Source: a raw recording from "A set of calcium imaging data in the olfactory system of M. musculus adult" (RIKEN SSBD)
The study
In vivo two-photon GCaMP imaging of sensory neuron cell bodies, their axon terminals in olfactory bulb glomeruli, and mitral/tufted cell dendrites and cell bodies. The collection compares activity during nasal airflow (natural breathing, artificial sniffing or continuous flow) and during odors at several dilutions.

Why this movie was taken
It is one odor trial of many, not chosen for its content. A living, tracheotomized adult mouse expresses GCaMP3 (brighter when calcium rises) in mitral/tufted cells; that these are dendrites in glomeruli is inferred. Odor: acetophenone 1:100 (inferred from the file label), for 12 s. Artificial sniffing, one cycle per 0.6 s (inferred). Stimulus times are not recorded; onset near 55 s is inferred from sampled trials of this series, which would put the end near 67 s. Both panels show the same 509 x 24 µm strip, 0.66 µm per pixel, enlarged 3x. Top: fluorescence. Bottom: dF/F against the mean of 48-53 s (black no change, red +30%, yellow +80%, white +150% or more, blue -25%, cyan -50%), blurred 4 µm. 264 frames, 0.106 s apart, each the mean of 3 scans, cover 48.0-75.9 s of an 81 s recording. No motion or bleaching correction.

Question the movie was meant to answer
Does fluorescence change around the odor period, where along the strip, in which direction, and does it follow the sniff cycle?

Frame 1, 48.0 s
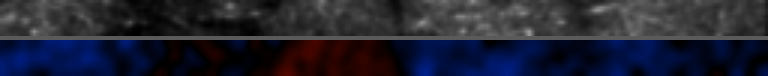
Mitral and tufted cells, the output neurons of the olfactory bulb, each send an apical dendrite into a single glomerulus, where it branches into a tuft and receives glutamate from sensory axons that share one odorant receptor. Periglomerular and other interneurons shape that input, and dendritic spikes and synaptic currents raise calcium, which GCaMP3 reports. The strip probably crosses several such tufts: fine-textured neuropil forms patches some 70 to 120 µm wide, a typical glomerular size, separated by a dim gap and a narrow dark seam where little labelled dendrite lies.

Artificial sniffing draws air across the epithelium every 0.6 s. In other work, airflow alone can drive the bulb rhythmically, partly because sensory neurons respond to mechanical stimulation. Acetophenone, expected near 55 s, will test which glomeruli are excited, suppressed or unaffected.

For now the tufts are presumably in their pre-odor state, but they are not uniform. One central glomerulus sits modestly above its own 48–53 s mean, with the change stopping sharply at its border, while the tufts on both sides sit slightly below theirs. That confinement suggests separate glomerular activity rather than global drift. The cause could be sniff phase, spontaneous activity or slow decay from earlier drive; one frame cannot distinguish these.

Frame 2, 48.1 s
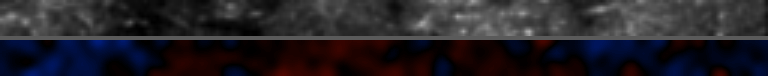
Calcium in the tuft just beyond the dark seam has probably edged up, from slightly below its 48-53 s mean to around or just above it, while the central glomerulus stays modestly high. The outermost tufts at both ends remain mostly below their means, so the shift is not uniform along the strip. The dendritic texture stays in place, which argues against a large sideways movement, though a small change in focus could still contribute.

The interval covers only about a sixth of a sniff cycle. Neighbouring glomeruli could be reaching different phases of airflow-driven input, since receptor type and local inhibition affect timing in other work, and GCaMP3 would smooth such signals. However, a change this small over one frame may be just noise; only a return every 0.6 s would support sniff locking. The earlier sharp border at the seam has largely faded, weakening the case for stable separate activity in the central glomerulus.

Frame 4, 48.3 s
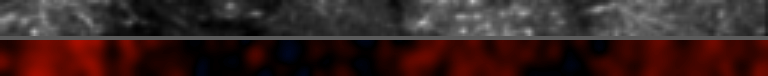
The tufts at both ends of the strip have probably taken in a pulse of calcium: within about 0.2 s, both went from below their 48-53 s means to clearly above, most strongly at the end farthest from the seam. The tuft just beyond the seam also rose but peaked about one frame earlier and is already slipping back, while the central glomerulus has fallen to around its mean. The rise spans whole tufts over successive frames, so noise, which I favoured for the small change at 48.1 s, is now less likely.

No odor is expected yet, so airflow-driven sensory input is a good candidate, with the central glomerulus at a different phase from its neighbours. Glomerulus-specific sniff timing is known from other work. Brain pulsation, which can shift focus, remains possible because some fine bright spots in the far tuft also sharpened. Repetition near 48.9 s would favour sniff locking.

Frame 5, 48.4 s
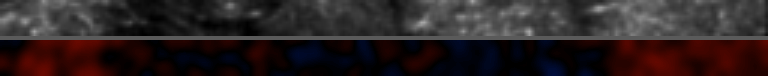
Calcium is falling in most of the strip, but the tufts are not falling together. The far tuft, which made the largest of these pulses, has lost nearly half its excess above the 48-53 s mean. The tuft just beyond the seam, which peaked first, has dropped from modestly raised to around or slightly below its mean, and the central glomerulus sits at or just under its own. The tuft at the opposite end stays raised, so its pulse is outlasting the others.

This fits brief inputs with glomerulus-specific timing, perhaps driven by airflow and curtailed by periglomerular inhibition. Measured from the low level at 48.0 s, the far tuft has given up only about a quarter of its rise. The seam tuft has lost more than half of its remaining rise in 0.1 s, which is brisk for GCaMP3, whose decay was about 0.22 s in beating heart cells [PMC4630588], but it had already begun to fall. Some focus shift or noise remains possible. The animal breathes through a tracheal opening, so its breathing movements need not match the artificial sniffs. A return near 48.9 s remains the useful test.

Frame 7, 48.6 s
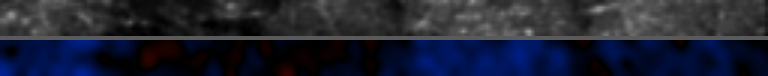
Calcium in three tufts has probably fallen to the low point of a rhythm, though they fell in sequence. The tuft just beyond the seam dropped clearly below its 48-53 s mean first and has sunk only slightly since. The far tuft, across the dim gap, swung from raised to slightly low over the same frame and sank further in the next. The tuft at the opposite end was last, still slightly raised at 48.5 s and below its mean only now. The seam tuft also led the rise, so its phase lead has held through the fall. The central glomerulus shows only patchy flicker.

The flanking tufts were also low at 48.0 s, by almost the same amount, so their return after one 0.6 s cycle modestly favours sniff-timed input, though the central glomerulus does not match its earlier raised state. These lows need not mean inhibition, because the mean includes the peaks. Fine dendritic detail stays in place, so sideways movement is unlikely to make the pulses, although a small rhythmic change of focus is still possible.

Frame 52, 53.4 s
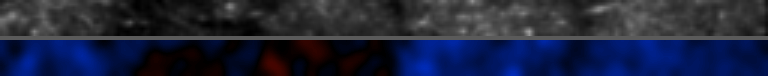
Before the expected odor, the flanking tufts are still cycling through small calcium pulses about every 0.6 s, swinging roughly 12-20% from low to high. Near 53 s the tuft beyond the seam rises first, the far tuft across the dim gap peaks about a frame later, and the tuft at the opposite end is last. By 53.4 s all three are again below their 48-53 s means, about 0.6 s after their previous low. The lows are slightly deeper than at first, most in the opposite-end tuft, whose resting level has slipped a few percent; bleaching, focus or falling tone could do that.

The order near 48.3 s was similar, so each tuft seems to keep its own latency. On average the seam tuft leads the far one by only about 0.04 s and the opposite end trails that by another 0.02 s, less than a frame. This strengthens the case for sniff-timed input, with lags perhaps set by receptor type, airflow or local inhibition. A single shared focus shift would not easily give staggered pulses.

The central glomerulus is not silent. It carries a small ripple of about 3-4% at the same period, sitting about 0.2 s ahead of the far tuft, so it tends to be lowest just after its neighbours peak. Mitral/tufted cells can be briefly suppressed by inhaling clean air in other work [PMC6597857], which is one possible cause.

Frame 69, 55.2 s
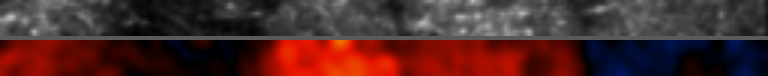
The central glomerulus has probably received its first strong acetophenone-driven input. Its mitral/tufted dendrites showed only a tiny airflow ripple and sat within a few percent of their 48-53 s mean until 55.1 s, then jumped to about 30% above it within one frame, and to about 40% or more in places. The onset matches the inferred odor time and fills the glomerulus up to its borders, as expected if sensory axons sharing an acetophenone-sensitive receptor fired together. Weak airflow drive evidently does not predict a weak odor response.

The preceding sniff cycle was ordinary: the seam tuft led and the opposite-end tuft lagged, with small peaks between 54.8 and 55.0 s. Now the seam and far tufts have gone from below their means to roughly 15% above, more than in that cycle and about a frame early, so odor probably adds to their airflow input. The opposite-end tuft remains slightly low, which its usual lag could explain.

Dendritic detail brightens in place, making focus movement an unlikely main cause.

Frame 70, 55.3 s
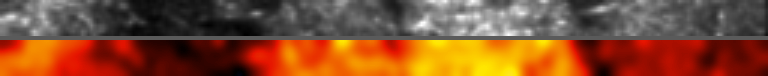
Acetophenone is now strongly driving the tuft beyond the seam, which has overtaken the central glomerulus. In one frame its mitral/tufted dendrites went from about 15-20% to 65-70% above their 48-53 s mean, several times their airflow pulses, supporting odor drive on top of that rhythm. The central glomerulus led, but its rise has slowed, reaching about 50%. Such a stagger could reflect different receptor affinity, odor arrival or early periglomerular inhibition; GCaMP3's own rise time blurs a 0.1 s difference.

The far tuft has climbed to about 40%, nearly 50% in its core, so it too probably receives odor input. The opposite-end tuft has only now moved, from slightly low to about 18% above. No airflow pulse before this took it past about 8%, so it is probably receiving some odor drive as well, a frame behind the others.

The dim gap barely changes and the seam tuft's response stops sharply at its outer border, as expected for separate glomerular inputs rather than a focus shift.

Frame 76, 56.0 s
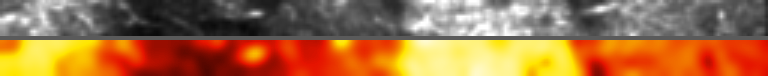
Acetophenone input now arrives in sniff-timed packets, and each glomerulus handles them differently. The tuft beyond the seam reached about 95% above its 48-53 s mean by 55.5 s, fell to about 65% at 55.7 s, then rose to roughly 110% on the next cycle, nearly 120% in its brighter part, so the second packet built on calcium left from the first. The far tuft rose to about 73%, dipped by only 10 points, and then reached about 80%, suggesting longer-lasting input or slower calcium clearance. The central glomerulus had already peaked near 50% at 55.3-55.4 s. It sank to about 27% and recovered only to about 40%, perhaps through periglomerular inhibition, presynaptic suppression or receptor adaptation.

The opposite-end tuft's pulses grew from about 35% to about 45%, far beyond its airflow pulses, so odor drive there is now hard to doubt. A small structure in the dim gap, perhaps a dendrite or juxtaglomerular cell body, stayed raised through the trough.

The shared, quick dip at 55.7 s could include some tissue movement, but its unequal depth and the sustained rises show it cannot explain the response.

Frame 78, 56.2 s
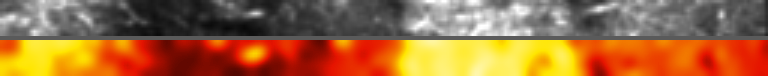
The second odor packet is passing its peak, and calcium is now declining in all four glomeruli, starting at slightly different times. In the tuft beyond the seam, mitral/tufted dendrites held near 110% above their 48-53 s mean through 56.1 s, about one 0.6 s cycle after their earlier peak, and have now slipped to roughly 100%. The central glomerulus started falling a frame earlier, most clearly toward the dim gap, and is down to about 30%. This early, patchy fall fits weaker or inhibited input, though a single glomerulus with unevenly driven dendrites would look the same.

The far tuft has eased from about 82% to 74%. The opposite-end tuft peaked a little above 50% at 56.1 s and is already back to about 43%, so neither is holding its calcium.

The small structure in the gap edges up to about 70-75% while the glomeruli on either side dim. That suggests its own slower calcium signal, not out-of-focus light from the glomeruli, and it probably belongs to a single dendrite or cell body.

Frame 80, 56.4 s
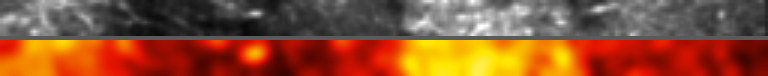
Mitral/tufted dendrites are losing calcium between odor packets throughout the strip, with the low point coming about one 0.6 s sniff after the 55.7 s dip. The tuft beyond the seam has sunk from roughly 100% to about 72% above its 48-53 s mean, lower toward its outer border. That floor is slightly above the 66% of the last trough, so some calcium may be building up from packet to packet, although one small difference is weak evidence.

The far tuft dropped from about 74% to 52%, mostly in the first 0.1 s, then slowed, and its floor is lower than in the last trough. The opposite-end tuft fell from about 43% to 21%, half its level, so in these two tufts little is being carried over.

The central glomerulus remains patchy, down from about 30% to 22%. The small gap structure held near 60-68%, consistent with its own slower clearance, while the broad, quick fall elsewhere still allows a minor contribution from tissue movement.

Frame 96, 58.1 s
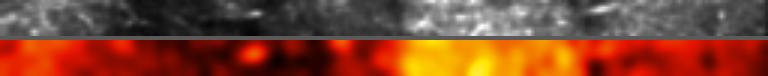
Acetophenone drive has settled into repeated sniff-timed packets, with less calcium left between them. The tuft beyond the seam still peaked near 100% above its 48-53 s mean at 57.8-57.9 s, not far below its earlier 110%, but it reached about 58% at 57.5 s and is down to 64% at 58.1 s, against a floor of 72% at 56.4 s. The far tuft peaks near 60% and now drops to about 31%. Any build-up of calcium from packet to packet has therefore not lasted. Receptor adaptation or feedback inhibition of sensory terminals may be trimming the sustained part of the input while each inhalation still excites the dendrites.

The opposite-end tuft peaks near 45% about a frame after the seam tuft, but at 57.7 s it was already starting up along with the others, so its lag is now only a fraction of a frame. The central glomerulus stays weak and patchy, with packets of about 30%. The small gap structure has faded from roughly 65-75% to about 45% and rides small sniff ripples on the way down, which supports a slow decay of its own on top of some rhythmic input, though a slight focus drift could contribute.

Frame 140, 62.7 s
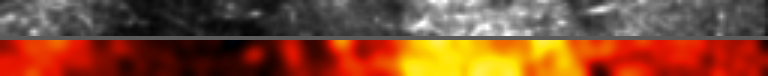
Acetophenone still excites the dendrites on every sniff, but the glomeruli are adapting at their own rates. The far tuft has lost a good share: its peaks fell from about 60% to 40% above the 48-53 s mean, and its lows from about 30% to 13%. The tuft beyond the seam still peaks near 87%, with lows around 45%. It makes most of its rise within one frame and falls over about three, as expected when a brief volley of receptor input is followed by slower calcium clearance.

This uneven loss fits receptor adaptation or feedback inhibition of sensory terminals better than bleaching, though slow focus drift could add to it. After a 30 s odor, reduced glomerular responses in mice were traced mainly to the sensory neurons themselves [PMC4585128]. The opposite-end tuft still swings between about 10% and 35%, bottoming a frame after the far tuft in this cycle.

The central glomerulus stays weak overall, but it has hardly adapted since 58 s, still peaking near 30%. A thin process and a small bright spot within it pulse most, probably a few better-driven dendrites. The small gap structure has faded to about 15-30%, and its sniff ripple now stands out because the slow component beneath it has shrunk.

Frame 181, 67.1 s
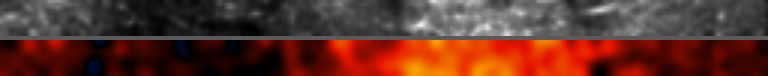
The dendrites still receive a larger packet on each sniff than before odor, and the calcium left between packets has sunk only a little further. Around 66.8 s, peaks nearly match those near 62.7 s: about 78% above the 48-53 s mean in the seam tuft, 35% in the far tuft and 31% in the opposite-end tuft. The preceding lows, near 66.6 s, are roughly 34%, 6% and 6%. Adaptation has therefore slowed to a creep in all three. The central glomerulus goes the other way: its packets have edged up from about 31% to 34%, so it now matches the far tuft. Sensory terminals may be firing less between inhalations while inhalation itself still drives them well. The slow sag is small enough that bleaching or focus drift may contribute, although the dim gap stays a few percent above its mean.

The opposite-end tuft starts up in the same frame as the others, so its lag has shrunk to less than a frame. The small gap structure now mostly follows the sniffs, its slow component nearly gone.

The fall to 67.1 s still looks like an ordinary trough; although it coincides with the inferred odor end, only a missing or smaller next packet would show offset.

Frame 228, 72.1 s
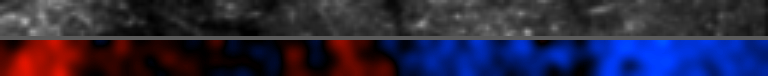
Acetophenone drive has ended, leaving the glomeruli in different after-states. In the tuft beyond the seam, mitral/tufted dendrites miss the packet due just after 67.2 s; their calcium slides from about 43% at 67.1 s through the 48-53 s mean near 67.6 s, then stays mostly 5-18% below it with pulses about half their pre-odor size. The opposite-end tuft undershoots more. It is below its mean by 67.3 s and about 20% below from 68.3 s, bottoming near -23% at 70.2 s, with its airflow rhythm almost abolished until about 70 s. A small ripple has since returned, still late: it has not risen at 72.1 s when the others have.

The far tuft misses no beat. Packets of about 27-30% follow the offset, grow to 40% near 69.2 s, and still swing from near zero to 36%, against about 20% low to high before odor. Its packets late in the odor were no bigger, so they may have owed less to acetophenone than they seemed. Airflow alone, lingering odor or reduced local inhibition could sustain them.

The central glomerulus skips one packet, then pulses to 15-23% from 68 to 70.5 s, in step with the far tuft, before weakening. Its tiny ripple before odor ran about 0.2 s out of step, so suppression by airflow has probably given way to excitation. The sharp contrast at the seam, and the loss and return of pulses, suggest adapted receptors or lasting inhibition rather than uniform bleaching, though local focus drift could contribute.

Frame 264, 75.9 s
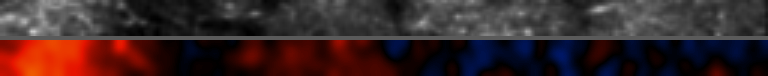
With acetophenone probably long gone, the mitral/tufted tufts are regaining their airflow pulses, though not yet their full resting calcium. The opposite-end tuft recovers most. Its swing grows from about 5% near 72 s to 12-13%, its pre-odor size, and its peaks climb from about -16% to within a percent or two of its mean, still up to a frame late. The seam tuft's lows stay near 14-19% below its mean, but over the last cycle it swings from -14% at 75.6 s to about +1% at 75.8 s, a somewhat larger packet than near 72 s. Part of the difference from 72.1 s is sniff phase, since that frame caught an early rise and this one sits near a peak. Receptors recovering from adaptation, or fading local inhibition, could restore these pulses; bleaching alone could not.

The far tuft still swings from about 2% to 35%, larger than before odor, perhaps through lingering odor or lasting disinhibition.

The central glomerulus pulses weakly, between about zero and 10%, less than earlier in the recovery but still in step with the far tuft rather than against it. Rhythmic tissue movement may contribute to these near-synchronous swings, though sideways shifts at the sniff rate are far too small to explain them.

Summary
Mitral and tufted cells send dendritic tufts into glomeruli, where sensory axons excite them and local interneurons shape that input. The glomerular identity of these tufts is inferred. GCaMP3 reported the dendrites' calcium. Before odor, the flanking tufts made small calcium pulses every 0.60 s, probably driven by airflow, with the seam tuft leading the far tuft by about 0.04 s and the opposite-end tuft last. The central glomerulus carried only a 3-4% ripple, roughly 0.2 s out of step with the far tuft.

At about 55.2 s acetophenone probably arrived. The central glomerulus jumped first, to about 50%, but soon weakened to 30-35%. Averaged over each tuft, the seam tuft reached about 110% above its mean near 56 s, the far tuft about 80% and the opposite-end tuft about 50%. Drive came in sniff-timed packets. Peaks and the calcium between them sank mostly in the first 6-7 s, then slowly, probably through adaptation or inhibition.

After a last packet near 66.8 s, calcium fell from about 67.1 s and passed baseline in the seam and opposite-end tufts by 67.3-67.7 s. The opposite-end tuft undershot to about -23% at 70.2 s, nearly losing its rhythm, then recovered its pulses. The seam tuft stayed 5-18% low until late. The far tuft kept pulsing strongly to 75.9 s.

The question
Yes, for change, place and direction, and nearly so for rhythm. Fluorescence rises at about 55.2 s and falls from about 67.1 to 67.7 s, matching the inferred 12 s odor. Responses during odor are increases, strongest in the seam tuft and weakest in the dim gap; sustained decreases appear only afterward, in the seam and opposite-end tufts. The signal follows a 0.60 s cycle before, during and after odor, as expected for the artificial sniffs. Three repeat trials of the same field show the same spatial pattern, central lead and after-states. However, no sniff or odor timing was recorded, so the rhythm cannot be tied to a sniff phase. Sideways movement at the sniff rate was under 0.1 µm, but focus movement was not measured. Without a blank or another odor, odor specificity is untested.

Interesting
1. *Early, brief central response.* The central glomerulus led at 55.2 s yet was weak by 56.0 s, while its later packets hardly adapted. Sensitive receptors that adapt quickly, or strong periglomerular inhibition, could do this. Confident of the pattern, which repeats in the sister trials, not of the cause. Test: several dilutions, imaging sensory terminals, and blocking GABA-B receptors.

2. *Opposite after-states and a phase change.* The far tuft's pulses swing about 33% after odor against 20% before, no smaller than late in the odor. The central glomerulus goes from a small out-of-step ripple to in-step pulses of up to 23%, as if airflow suppression [seen in some mitral/tufted cells, PMC6597857] gave way to excitation. The opposite-end tuft is instead silenced for about 3 s and then recovers, which steady bleaching or drift would not give. Lingering odor or disinhibition could sustain pulses; adaptation or inhibition could cause the dips. Confident of the pattern, not the cause. Test: longer recovery, blank trials, an odor sensor, and briefly stopping airflow.

3. *A slow structure in the dim gap.* It held about 70-75% near 56.2 s and faded to about 45% by 58.1 s and 15-30% by 62.7 s, with a small sniff ripple riding on this decay almost from the start. It may be a single dendrite or juxtaglomerular cell with slow calcium clearance. Low confidence in identity. Test: a z-stack, sparse labelling and more repeated trials.

